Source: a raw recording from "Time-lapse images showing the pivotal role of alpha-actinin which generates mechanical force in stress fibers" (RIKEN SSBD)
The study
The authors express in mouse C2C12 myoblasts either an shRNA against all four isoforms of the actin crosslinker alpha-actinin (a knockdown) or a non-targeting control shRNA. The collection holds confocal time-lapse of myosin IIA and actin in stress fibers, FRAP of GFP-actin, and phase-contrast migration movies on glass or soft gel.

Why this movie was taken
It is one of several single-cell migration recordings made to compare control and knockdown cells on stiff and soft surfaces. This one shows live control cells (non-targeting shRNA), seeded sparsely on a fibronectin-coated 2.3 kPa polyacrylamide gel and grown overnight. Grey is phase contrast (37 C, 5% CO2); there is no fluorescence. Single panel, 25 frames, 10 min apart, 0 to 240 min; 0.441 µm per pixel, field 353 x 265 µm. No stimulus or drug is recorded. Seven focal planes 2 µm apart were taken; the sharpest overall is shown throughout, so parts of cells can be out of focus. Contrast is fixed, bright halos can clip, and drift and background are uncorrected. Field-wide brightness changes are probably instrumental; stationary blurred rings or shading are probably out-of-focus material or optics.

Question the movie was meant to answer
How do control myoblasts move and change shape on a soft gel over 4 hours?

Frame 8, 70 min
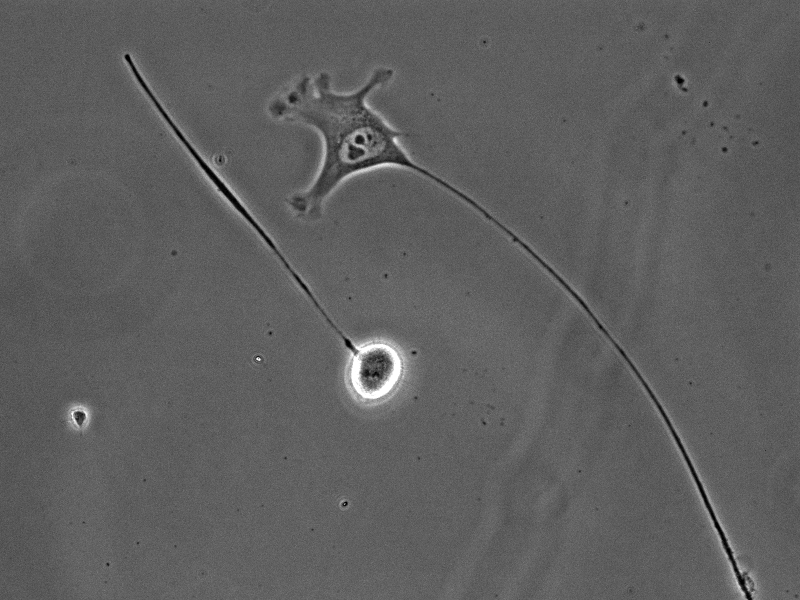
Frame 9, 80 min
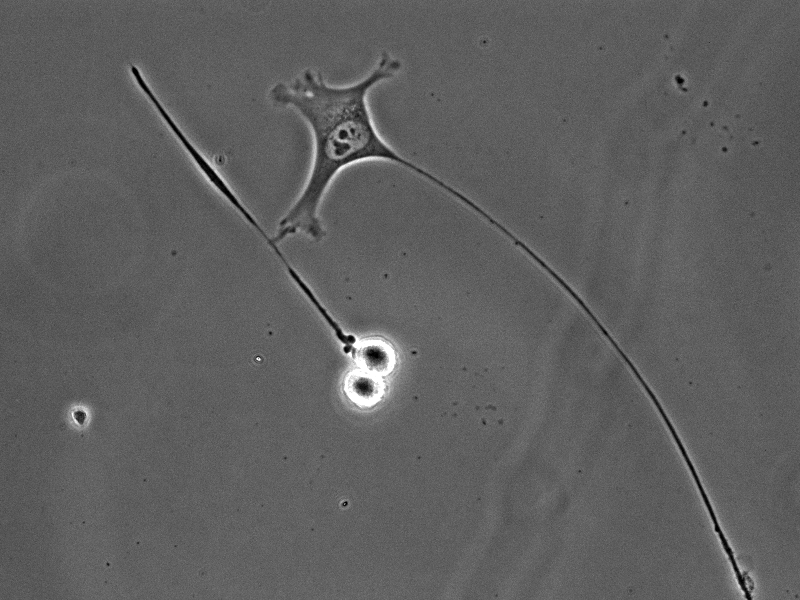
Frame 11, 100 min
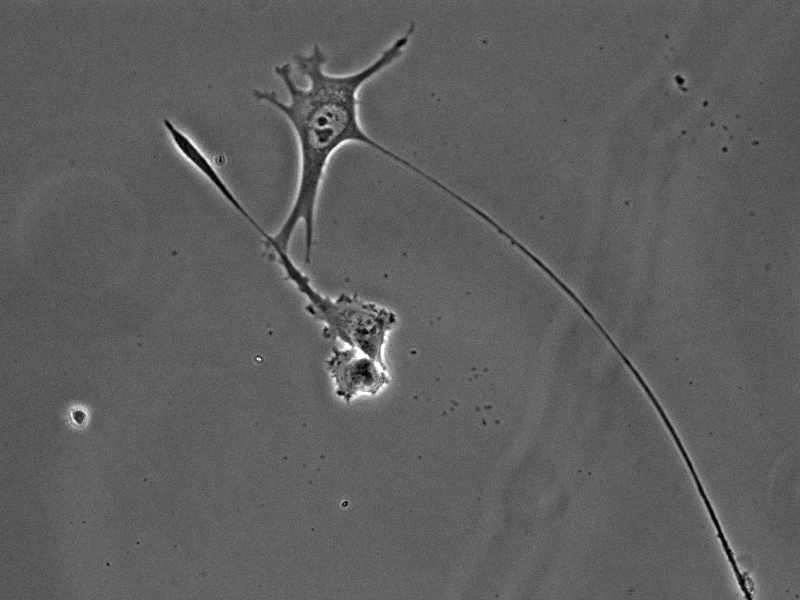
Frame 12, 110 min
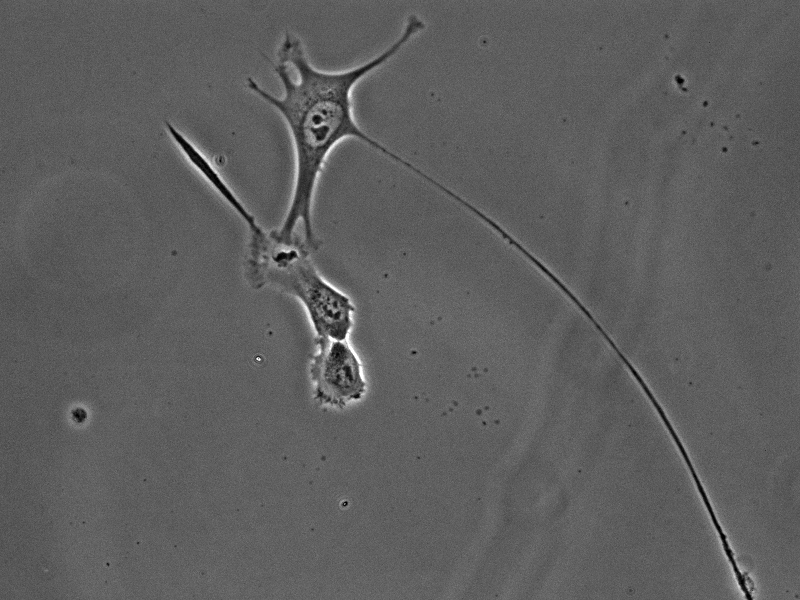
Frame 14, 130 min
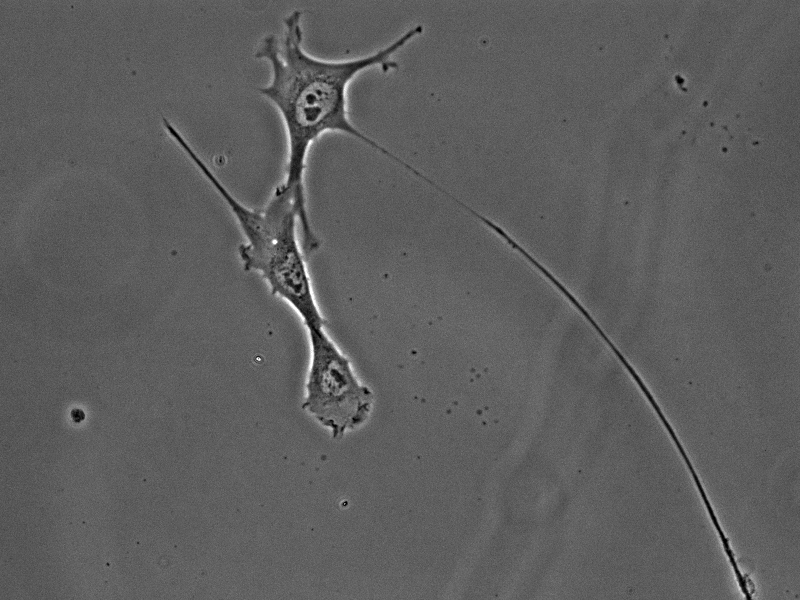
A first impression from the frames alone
The daughter that inherits the mother's tail spreads first and turns the old rear into its new front. Seen: the mother's tail stays attached through rounding and furrowing (70-80 min). It joins one daughter, which flattens before its sister (90-100 min), puts a broad ruffled lamella onto the tail base by 110 min and moves its nucleus that way, opposite to the mother's course. Known: adhesions that persist through mitosis can support daughter respreading. Inference: the tail carries positional memory, but inverted, with the adhesive rear becoming the front. The second division had largely lost its long arm by furrowing, and its daughters spread more slowly (30-40 min against 10-20 min). That fits, but it is one comparison.

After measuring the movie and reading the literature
Daughter cell crawls back along mother's inherited tail
In one division of a crawling muscle precursor cell that kept its long rear tail, the daughter attached to the tail flattened about ten minutes before its sister and crawled back along it, against the mother's original direction.

What cannot be settled comes first. Cause is untested: no tail was cut, no adhesion marked, and only one division here has a tail on one daughter alone. Earlier spreading is 1 of 1 pair, reversal of course 1 of 1, following a long inherited tail 2 of 3 daughters.

A crawling myoblast often drags a long tail. In this movie the mother moves down and right for 50 min (21 um, -44 deg) with its tail behind. It rounds with the tail attached and has furrowed by 80 min; the tail is continuous with the upper daughter by 90 min. That daughter flattens first: its halo is 23 units at 90 min against its sister's 57, level by 110 min. The order at 90-100 min holds in all nine measurement settings. It spreads a lamella over the tail base and travels 143 um net at 128 deg over 160 min; the tail lay at 132 deg, the division axis at 70-77 deg. So it goes along the tail, against the mother's course.

Several results trim this. The lamella appears where a neighbour was touching the tail, then forks along that neighbour; the far tail never leads. The timing gap is one frame interval. The second division, its long arm gone, also shows a sister difference, though both need 30 min.

One of five other movies has a completed division, in an alpha-actinin knockdown cell. Both daughters keep arms and flatten within about 10 min, so a head start cannot be tested; the mother's nucleus barely moves, so neither can reversal. The upper daughter first moves off the tail for 30 min, then sends a broad lamella up it and ends 54 um along it, with no neighbour. The lower puts its main front on a short arm while its long tail trails. Following a tail is neither neighbour-dependent nor obligatory.

Excerpting is an unlikely source: the sharpest plane of seven was kept throughout, field drift is at most about 2 px in the control and 0.2 px in the knockdown movie, and outlines agree with the halos. The 10-min interval does limit the timing.

The simplest account is known: attachments surviving mitosis guide respreading, as stated in PMC7614879, the nearest paper opened. PMC7619237 adds that long protrusions can persist through division. Left as new, and not found in print, is one retained migratory tail giving its heir a head start and turning its course. 'Inverted positional memory' remains untested inference. The record does not mention this and the source paper could not be opened. I rate it real but modest.

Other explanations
Likelihoods as main cause in the control cell, with the best explanation at 65%.
Neighbour contact draws the lamella: about 20%. Contact from 80 min at the very point of the first lamella, which then follows the neighbour. It does not readily explain flattening at 90 min, away from the contact, nor the knockdown daughter. It may also contribute alongside the tail.
Inverted positional memory, rear actively converted to front: about 7%. The distal tail never leads, one lamella lobe leaves it, and one of three heirs does not follow its long tail.
Separation along the division axis or chance: about 8%. The control course is about 60 deg off axis, the knockdown 37 deg off. For the timing gap alone chance is more likely, about 25%: it is one frame interval, and sisters with no long arm left also differ (35.7 against 55.2).
Focus, halo or excerpting artefact: under 3%.

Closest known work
PMC7614879 (opened, passages read): nearest. States that adhesions and retraction fibres persisting through mitosis guide daughter respreading and give a memory of the mother's footprint (citing earlier work), and that Ras makes sisters respread unequally. Same: persisting attachments guide daughters. Differs: MCF10A cells, many thin fibres; passages returned do not describe one thick migratory tail, a head start for its heir, or reversal of course. What is left as new is those three points, seen in one control pair.
PMC7619237 (opened, passages read): long protrusions can fail to retract, division keeps interphase front-rear shape and daughters differ. The knockdown cell, little rounded at metaphase, resembles this; the control cell rounds. That work concerns daughter size and fate, not a tail used as a new path.
PMC10165398 (opened, passages read): mitotic cells remodel adhesions so some remain to guide respreading; no polarity reversal.
PMC4931277 (opened, passages read): progenitor shape biases fate despite rounding; no tail.
PMC4910015 (not opened, search entry only): adhesion geometry and retraction set the spindle axis.

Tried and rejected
A 22-px disc per daughter overlapped the sister; replaced by a nearest-centre split. The first drift check in the knockdown movie failed because a moving cell lay in the box; two cell-free boxes give at most 0.2 px, so its angles need no correction. The halo order reverses in some settings at 110 min, when both sisters are flat. In control movie Fig7E_NTonGel_0207_14 a cell rounds at 220-240 min but does not divide in the record; not counted. The second division is a weak tail-free control: its long arm is present at 190 min and one daughter touches a neighbour.

